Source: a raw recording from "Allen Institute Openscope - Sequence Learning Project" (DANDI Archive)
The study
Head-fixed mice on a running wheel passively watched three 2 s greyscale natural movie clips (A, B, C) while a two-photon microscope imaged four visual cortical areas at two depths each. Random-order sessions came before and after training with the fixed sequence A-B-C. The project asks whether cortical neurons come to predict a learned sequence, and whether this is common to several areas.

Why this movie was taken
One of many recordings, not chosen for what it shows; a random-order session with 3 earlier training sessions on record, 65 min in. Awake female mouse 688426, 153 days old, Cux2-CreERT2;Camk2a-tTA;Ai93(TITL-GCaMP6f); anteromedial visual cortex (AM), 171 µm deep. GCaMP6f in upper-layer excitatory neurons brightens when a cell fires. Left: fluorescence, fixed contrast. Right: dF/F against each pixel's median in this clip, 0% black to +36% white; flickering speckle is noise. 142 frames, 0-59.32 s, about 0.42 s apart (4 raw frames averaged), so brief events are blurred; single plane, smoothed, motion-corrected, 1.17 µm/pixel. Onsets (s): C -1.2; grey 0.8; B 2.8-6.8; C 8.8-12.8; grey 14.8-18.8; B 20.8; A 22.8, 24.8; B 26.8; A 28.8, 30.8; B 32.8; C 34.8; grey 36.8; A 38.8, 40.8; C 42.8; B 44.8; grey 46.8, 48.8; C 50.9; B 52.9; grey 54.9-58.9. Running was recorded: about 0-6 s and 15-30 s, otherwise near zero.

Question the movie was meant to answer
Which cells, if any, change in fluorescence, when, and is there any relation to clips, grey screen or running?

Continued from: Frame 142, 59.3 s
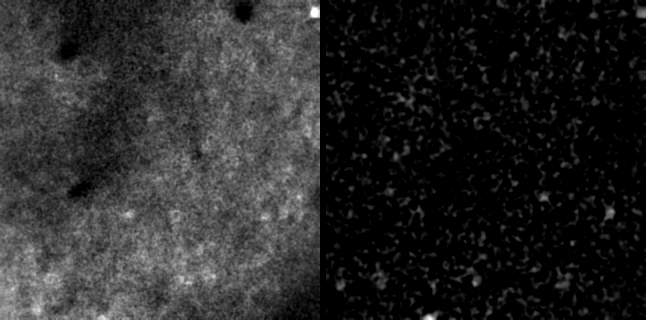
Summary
Upper-layer excitatory neurons in AM fire sparse bursts. Calcium entering with the spikes brightens GCaMP6f, and the signal fades as calcium is cleared, mostly within about a second. Over the minute, activity passed mainly between scattered single cells, many of which fired several times, such as a central soma (2.1, 8.0, 16.0, 22.3, 32.0, 34.1 and 58.1 s) and the cell beside the upper vessel (0.0, 3.8, 11.8 and 53.9 s). Loose groups broke this pattern:
- In the first C after running stopped (9.3 s).
- After C gave way to grey, as running resumed (15.1-16.4 s).
- Near two B onsets during running (21.0-21.5 s and 26.9-27.3 s), sharing two cells.
- In mid-A (41.7-42.1 s), late C (44.2 s) and mid-grey (48.4 s), with the mouse still.

Only the 48.4 s event, with at least ten somata, recruited more cells at one moment than chance overlap of independent firing would give. Several groups began nearly together but ended cell by cell, which fits brief shared input followed by different burst lengths. Near silence also occurred during clips, grey and running. The plane was stable: tissue structure away from active cells changed by no more than a few per cent, so depth shifts explain little.

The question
Partly. Many individual somata brighten briefly, most strongly the upper soma at 15.6 s, to about double its median. What drives them is mostly not established. An upper soma and one beside the dark band fired together at the B onsets of 20.8 and 26.8 s, both during running, after different images. The dark-band cell rose weakly at the B of 44.8 s too, and both were silent or nearly so at the other B onsets, two or more of them stationary. A visual response scaled by state or context would fit, but a few events chosen afterwards cannot show it. Across all active cells, locking to the clips was no clearer than shifted activity could give (p about 0.06), although the same measure finds clear locking in a primary visual cortex recording from another mouse. Cells began firing at similar rates with running and without (about 2.5 and 2.0 onsets per second over the field). Firing in grey without running (48.4-49.6 and 58.1-59.3 s) shows that neither a clip nor running is required, and quiet spells while running show that running is not sufficient. Learned order cannot be tested in one random-order minute.

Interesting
1. A field-wide event struck in grey with the mouse still (48.4 s), with the neuropil over 4% up. It could reflect shared recurrent input or brief arousal. Fairly sure of the event, unsure of the cause; a slight movement may add to the diffuse part. Test: record pupil size and face movement, and ask whether the same cells recur together more often than in shuffled data.

2. A few cells kept a preferred moment while failing on most presentations. The pair above fired in the first 0.7 s of B, and the vessel cell's clear bursts all came 1.0-1.4 s into B or C. In primary visual cortex, single-cell responses to a repeated movie come as episodes that are stable in time but variable in gain [PMC8397750]. Low to moderate confidence, because the cells were picked after the fact. Test: score these same cells over the rest of the session, split by running.

3. The corner body, bright at baseline, rose at 57.2-57.6 s together with a process leading from it and was at baseline by 58.5 s. It is probably a neuron with high sensor levels or high resting calcium, rather than an inert bright structure. Moderately sure, since it is cut by the border. Test: image it whole, and with a calcium-independent excitation wavelength.

